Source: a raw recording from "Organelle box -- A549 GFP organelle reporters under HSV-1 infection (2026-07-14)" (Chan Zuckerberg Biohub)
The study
Live A549 human lung adenocarcinoma cells, each well carrying one GFP-tagged organelle marker, are left uninfected or infected with mCherry-tagged herpes simplex virus 1 (HSV-1) at MOI 3 and filmed on a spinning-disk confocal.

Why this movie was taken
It is one of 18 uninfected control fields for this marker (wells A4 and B4), for comparison with 32 infected fields (C4 and D4). Top left: GFP-tagged MAP1LC3B, a marker for autophagosomes, as a maximum projection that may not span the cells' whole depth. Top right: label-free phase, one plane. Bottom left: the virus's mCherry channel, one plane; no virus was added in this well. Bottom right: Hoechst (DNA), one plane. There are 7 frames, at 0, 3, 6, 9, 12, 15 and 18 h after virus was added to the infected wells; 0.351 µm per pixel. Cells can move, divide or detach unseen between frames. Fluorescence is shown at fixed contrast with gamma 0.7, and the brightest parts can saturate. Bleaching, drift and focus are not corrected. Fields of one well may overlap and are not independent replicates. The field was not chosen for what it shows.

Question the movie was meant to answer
Without virus, how do the MAP1LC3B signal, the cells and their nuclei look over 18 h, and does anything change?

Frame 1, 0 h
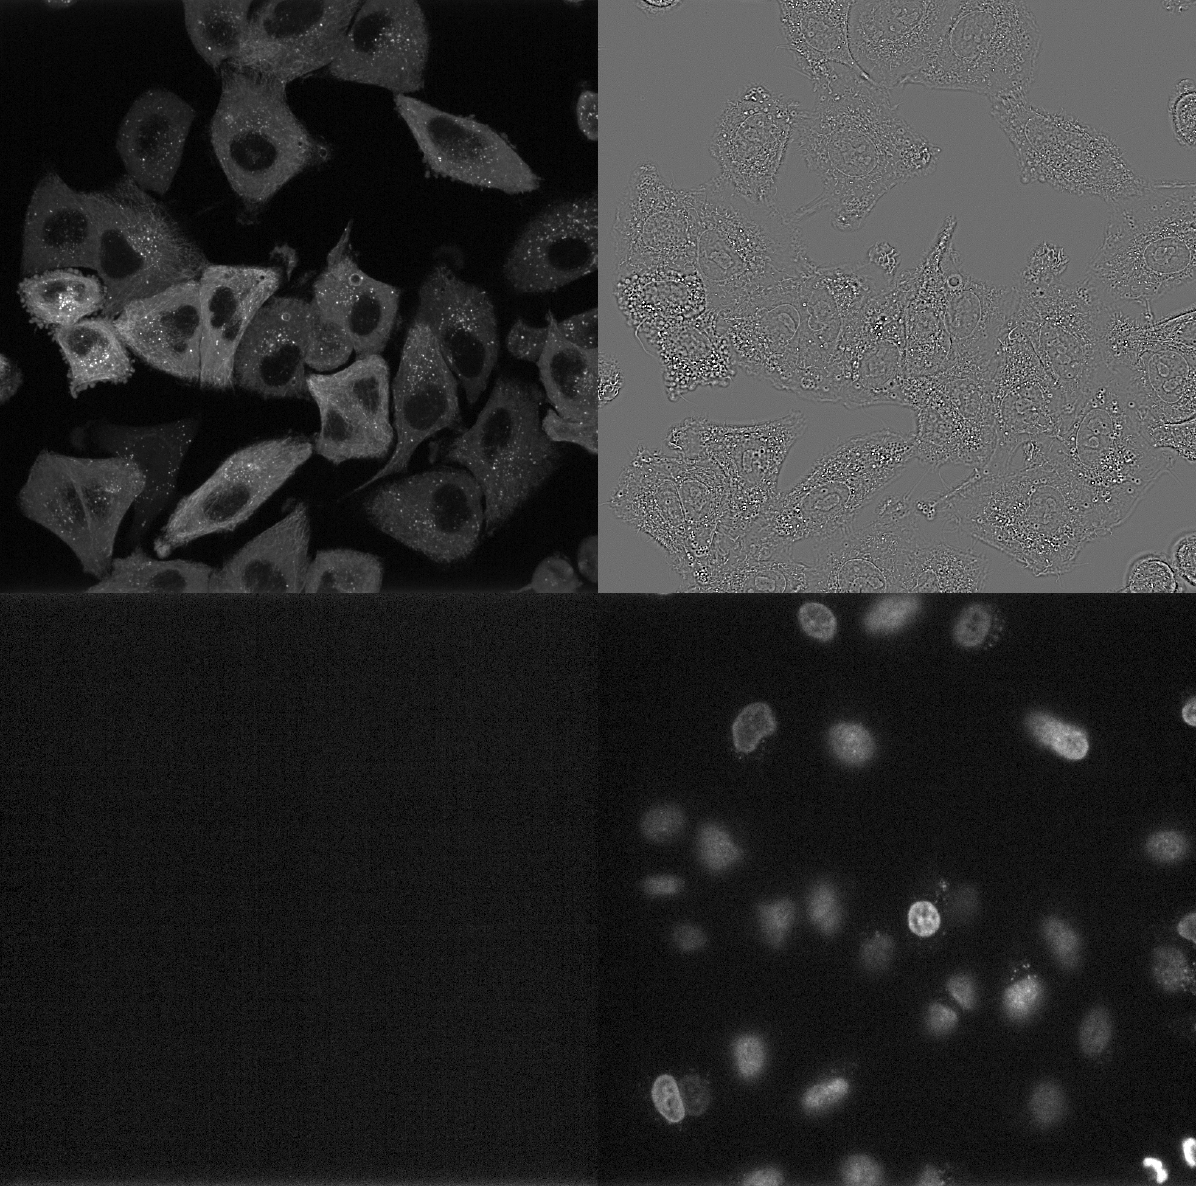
These A549 cells are running housekeeping autophagy, and this well shows how that looks without virus. MAP1LC3B is made as a soluble cytosolic protein. When autophagy starts, it is attached to lipid on growing autophagosome membranes, so diffuse signal becomes puncta, which are lost again as autophagosomes fuse with lysosomes. Puncta number therefore reflects the balance between formation and clearance, not flux alone. In other work, HSV-1 restrains autophagy, partly through ICP34.5 binding Beclin 1, though the effect depends on cell type (PMC9655901), so the infected wells need this baseline.

At 0 h most cells are spread and attached in loose patches that cover about half the field. Their MAP1LC3B is mainly diffuse in the cytoplasm, with nuclei standing out as darker areas and scattered puncta in many cells, consistent with basal autophagy. Overall brightness differs between neighbours, probably through reporter expression and cell thickness; two compact, granular cells at the left of the main patch are among the brightest. Most nuclei are smooth interphase ovals, some blurred because they lie off the Hoechst plane. One central cell holds two nuclei, either binucleate or just divided. In the lower corner, two touching rounded cells each carry one compact, bright chromatin mass, as sister cells do in telophase. Small Hoechst specks beside several nuclei may be dye in lysosomes or cytoplasmic DNA. The mCherry channel shows no viral signal, as expected.

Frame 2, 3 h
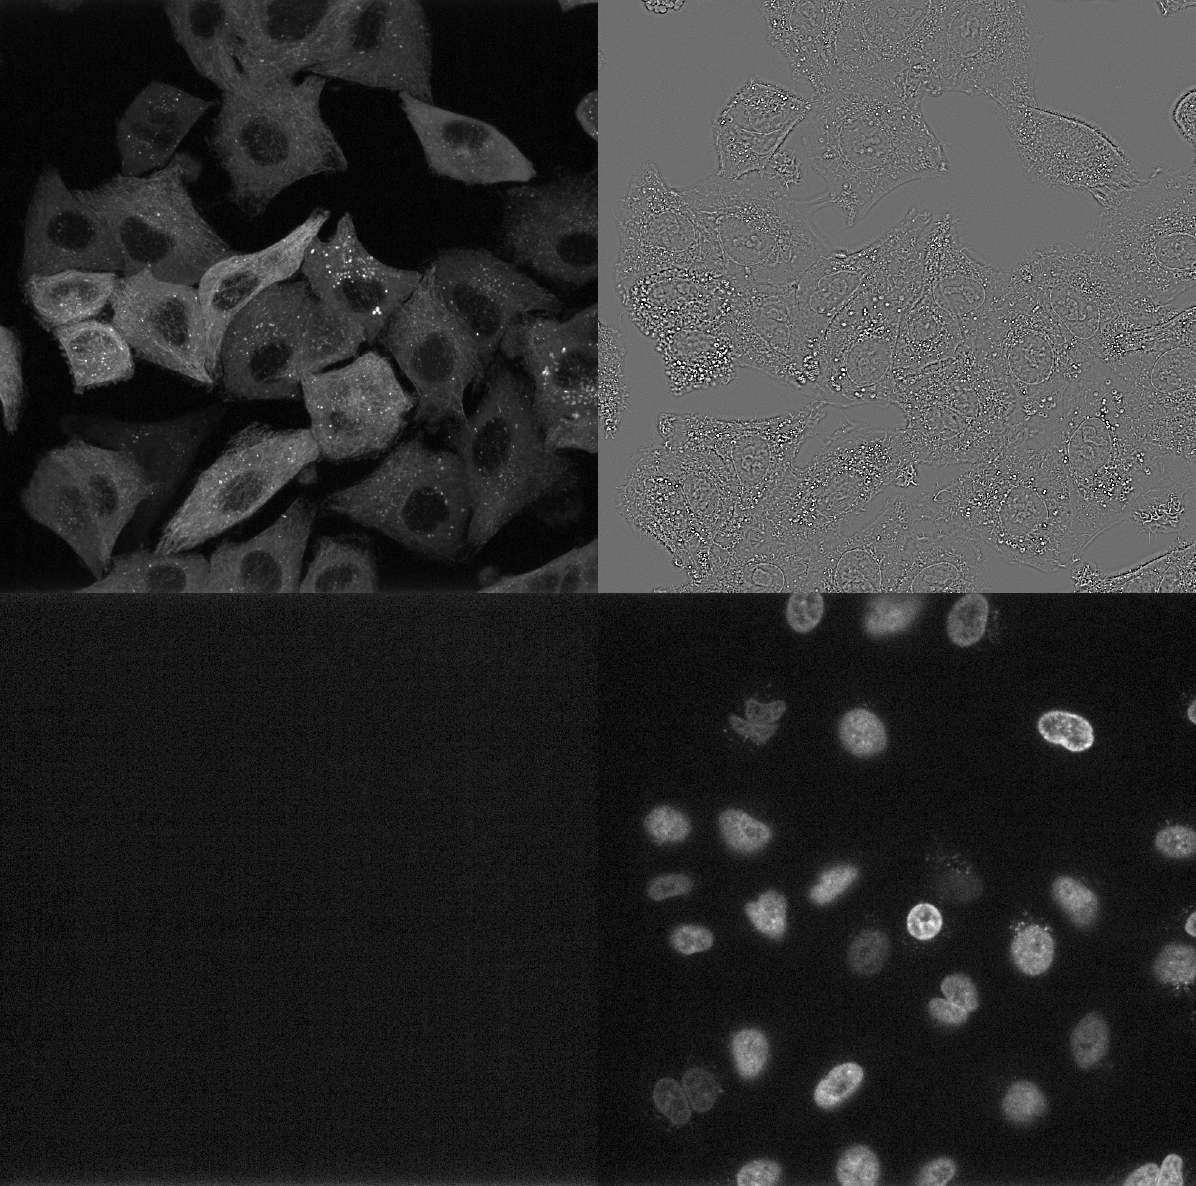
Two divisions finish in this interval while the patch keeps spreading. The upper-left cell divided unseen: its single kidney-shaped nucleus is replaced by two dim, irregular nuclei on either side of a border visible in the phase image, as expected for daughters early in G1 whose nuclei are still reshaping. The rounded pair in the lower corner has flattened and holds two adjacent, less condensed nuclei, so those sister cells left mitosis normally. The central cell still holds two nuclei with no border between them and is probably binucleate, whereas the adjacent nuclei at lower left belong to two neighbours separated by a visible seam.

Autophagosome load is diverging between cells. MAP1LC3B puncta thin out in several cells, including those at the top, and across the field fall from about 39 to 27 per 1,000 µm² of cell; spreading over a larger area explains part of this. One central cell and one at the right edge go the other way and now hold large, bright puncta. These are probably clustered or enlarged autophagosomes, from more formation or slower clearance; reporter aggregates are also possible. With no mCherry signal, such cell-to-cell differences arise here without virus. Crisper chromatin elsewhere may largely reflect focus or cell flattening.

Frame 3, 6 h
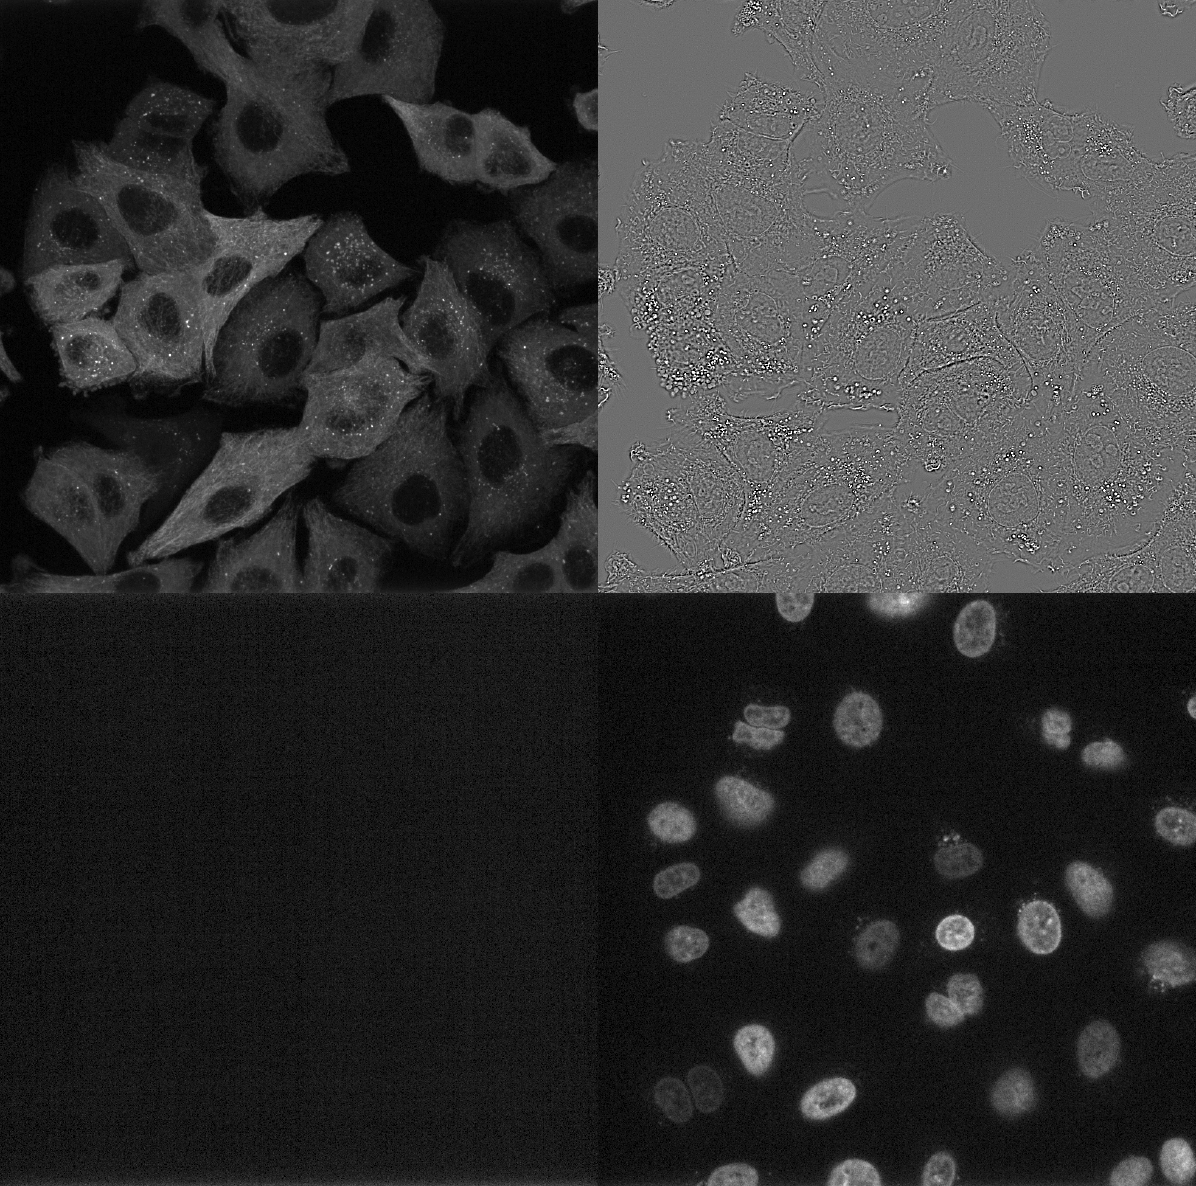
The upper-right cell divided in this interval: its single kidney-shaped nucleus, with bright, sharply rimmed chromatin at 3 h, is replaced by two smaller, dimmer nuclei in adjoining cell bodies. That earlier chromatin may have been late G2 or early prophase, but mitosis itself fell between frames. One daughter nucleus is pinched, perhaps still reshaping after division.

Autophagosome load has shifted again from cell to cell, while puncta density over the whole field is unchanged from 3 h. The largest, brightest MAP1LC3B puncta in the central and right-edge cells are gone, leaving many smaller or dimmer ones. Turnover, dispersal or break-up of clusters would explain this, and stable reporter aggregates now look less likely. Puncta stand out more in the two upper-left daughters and persist in the lower of the two compact granular cells, but the upper granular cell has lost most of its bright cluster. Even similar neighbours are therefore not changing in step.

The upper-left daughters now have clearly outlined, elongated nuclei pressed against a continuous cell border, so that division gave two attached, surviving cells. The central cell keeps its two nuclei without a border, which fits a binucleate cell, and mCherry remains blank.

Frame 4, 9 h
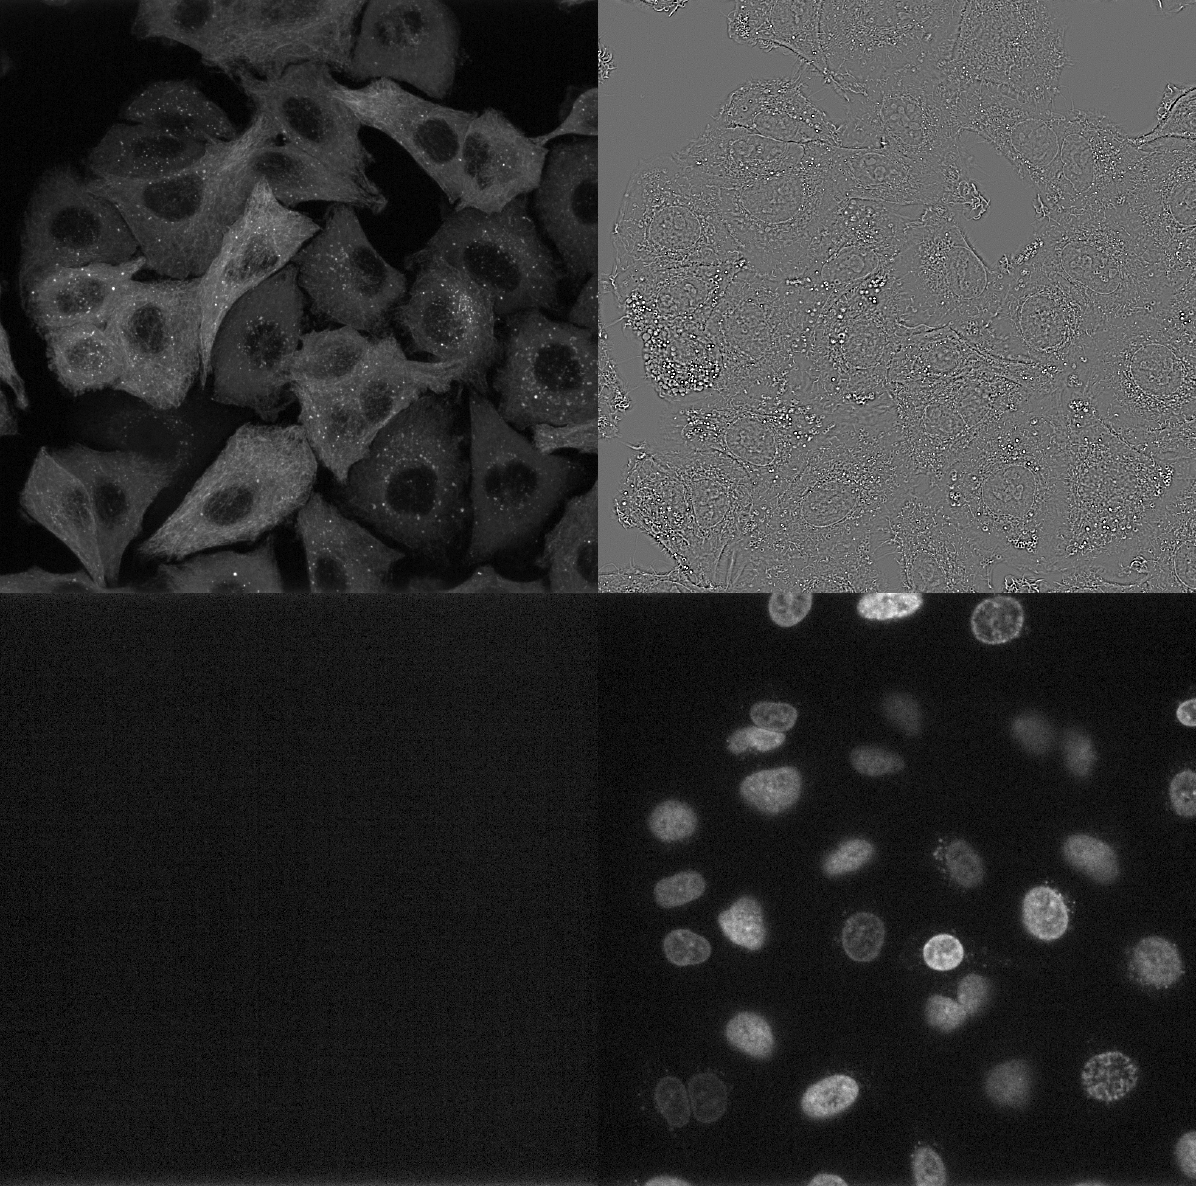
The population is still cycling, with cells at different stages. The large upper-central cell divided: its single round nucleus at 6 h is replaced by two smaller nuclei in what look like adjoining cell bodies, with mitosis again missed between frames. In the lower-right cell, smooth chromatin has condensed into coarse clumps within a round nuclear outline while the cell remains spread, which fits prophase. A top-edge nucleus has also become rounder, with rimmed, clumped chromatin, so that cell may be approaching mitosis, although sharper focus could contribute.

MAP1LC3B puncta now gather beside the nucleus in the cell right of centre. In other work, dynein carries autophagosomes along microtubules toward perinuclear lysosomes, so transport for clearance is a plausible cause. Puncta are less prominent in the central cell but persist around the nucleus at the right edge, with no common trend. The upper-right daughters have spread, helping to close the gap. The paired nuclei persist, and mCherry stays blank.

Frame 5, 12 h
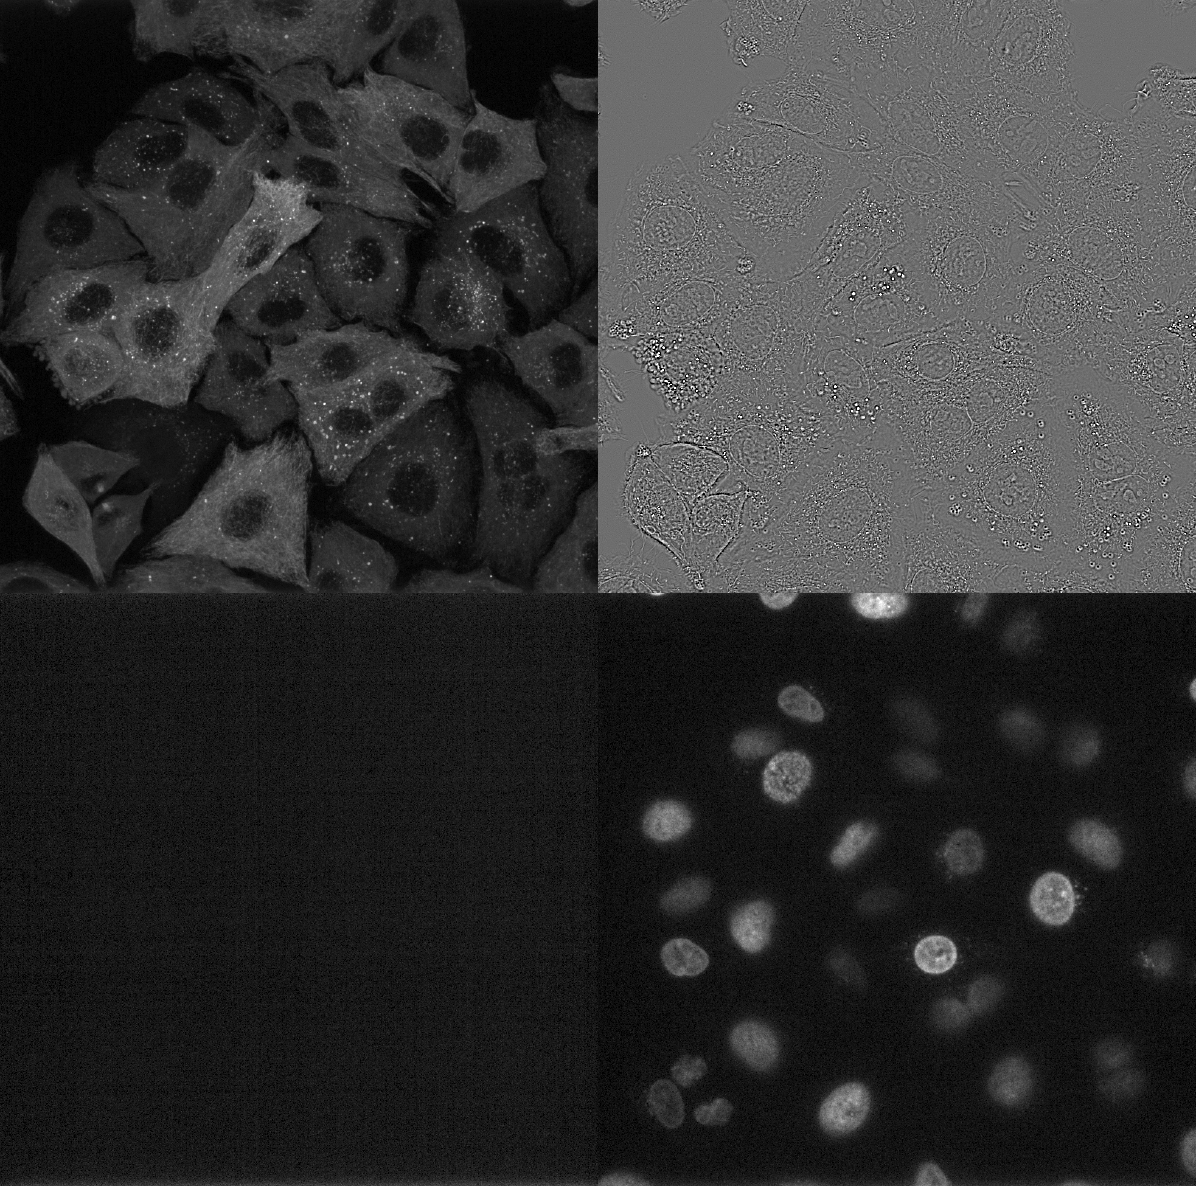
Mitosis dominates this interval: at least four cells passed through it between frames, but not all separated equally well. The rimmed top-edge nucleus has been replaced by two in adjoining cells, so that cell was approaching mitosis at 9 h. In the lower-left pair of neighbours, one nucleus stayed intact while the other gave way to two small, lobed nuclei in compact daughters, with bright MAP1LC3B signal at their junction, possibly a midbody remnant. A cell left of centre became two bodies with dim nuclei and a gap between them, although some of that dimness is focus.

The lower-right cell judged to be in prophase has segregated its DNA, but its two nuclei press flat against each other inside one broad cell. The only border seen in phase runs along the contact between the nuclei, and MAP1LC3B is continuous around both. Cytokinesis has therefore probably failed or been incomplete there.

The upper-left daughters' nuclei have moved apart on either side of their shared border. The nucleus beside them has rounded, with granular chromatin that may be early prophase.

MAP1LC3B puncta have become brighter in the central binucleate cell and its left-hand neighbours, suggesting more formation or slower clearance there. Spreading has nearly closed the upper gap, and mCherry stays blank.

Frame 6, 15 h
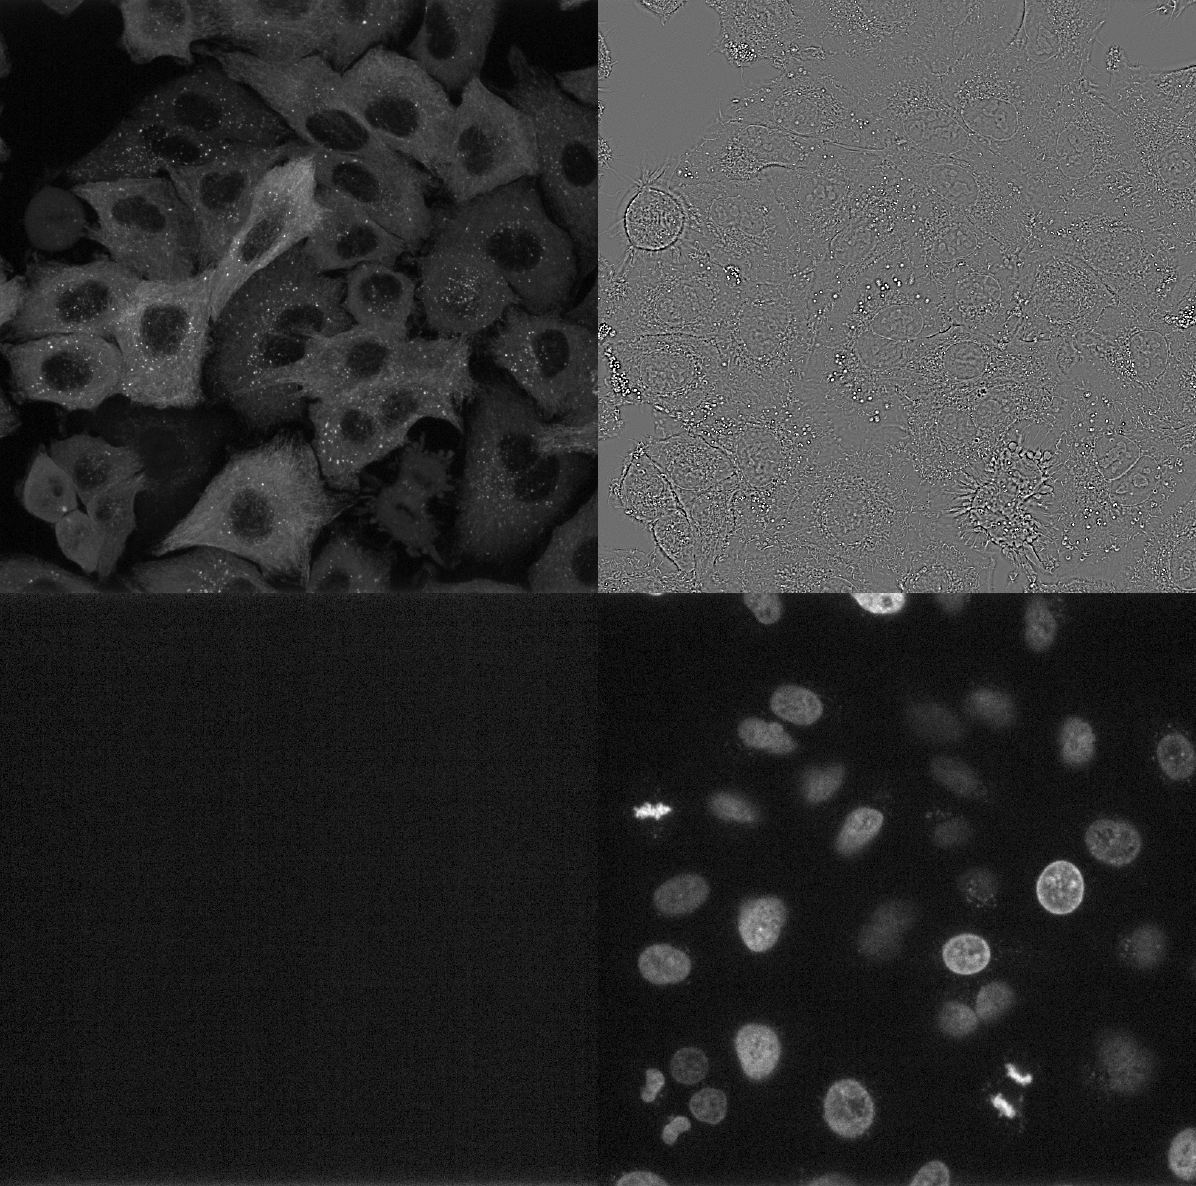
The movie now catches mitosis directly, with two cells at different stages. The left-edge cell, spread at 12 h, has rounded up on retraction fibres with its chromosomes in a metaphase plate seen edge-on. A cell at lower right, beside the one that kept two nuclei, has two parallel chromatin bars and a blebbing surface, showing anaphase separation. Both contain few distinct MAP1LC3B puncta. In other work, autophagosome formation is repressed from the onset of mitosis until division ends (PMC7138195), although rounding and limited projection depth could also hide puncta, and the left-edge cell already had few at 12 h.

At least three other divisions fell between frames. The granular upper-left nucleus became two, supporting prophase at 12 h. In the lower-left group, the intact nucleus was probably replaced by two lobed ones while the earlier daughters' nuclei rounded out. The cell above centre became two, with Hoechst specks beside both nuclei, as expected for partitioned cytoplasmic material.

The left-of-centre daughters, separate bodies at 12 h, now lie with nuclei touching in an apparently single cell; their cytokinesis may have reversed before the final cut, though overlap of two daughters is possible. The lower-right pair of nuclei likewise still shares one cell, with puncta gathered on one side of it. Puncta in the central binucleate cell have dimmed, and mCherry stays blank.

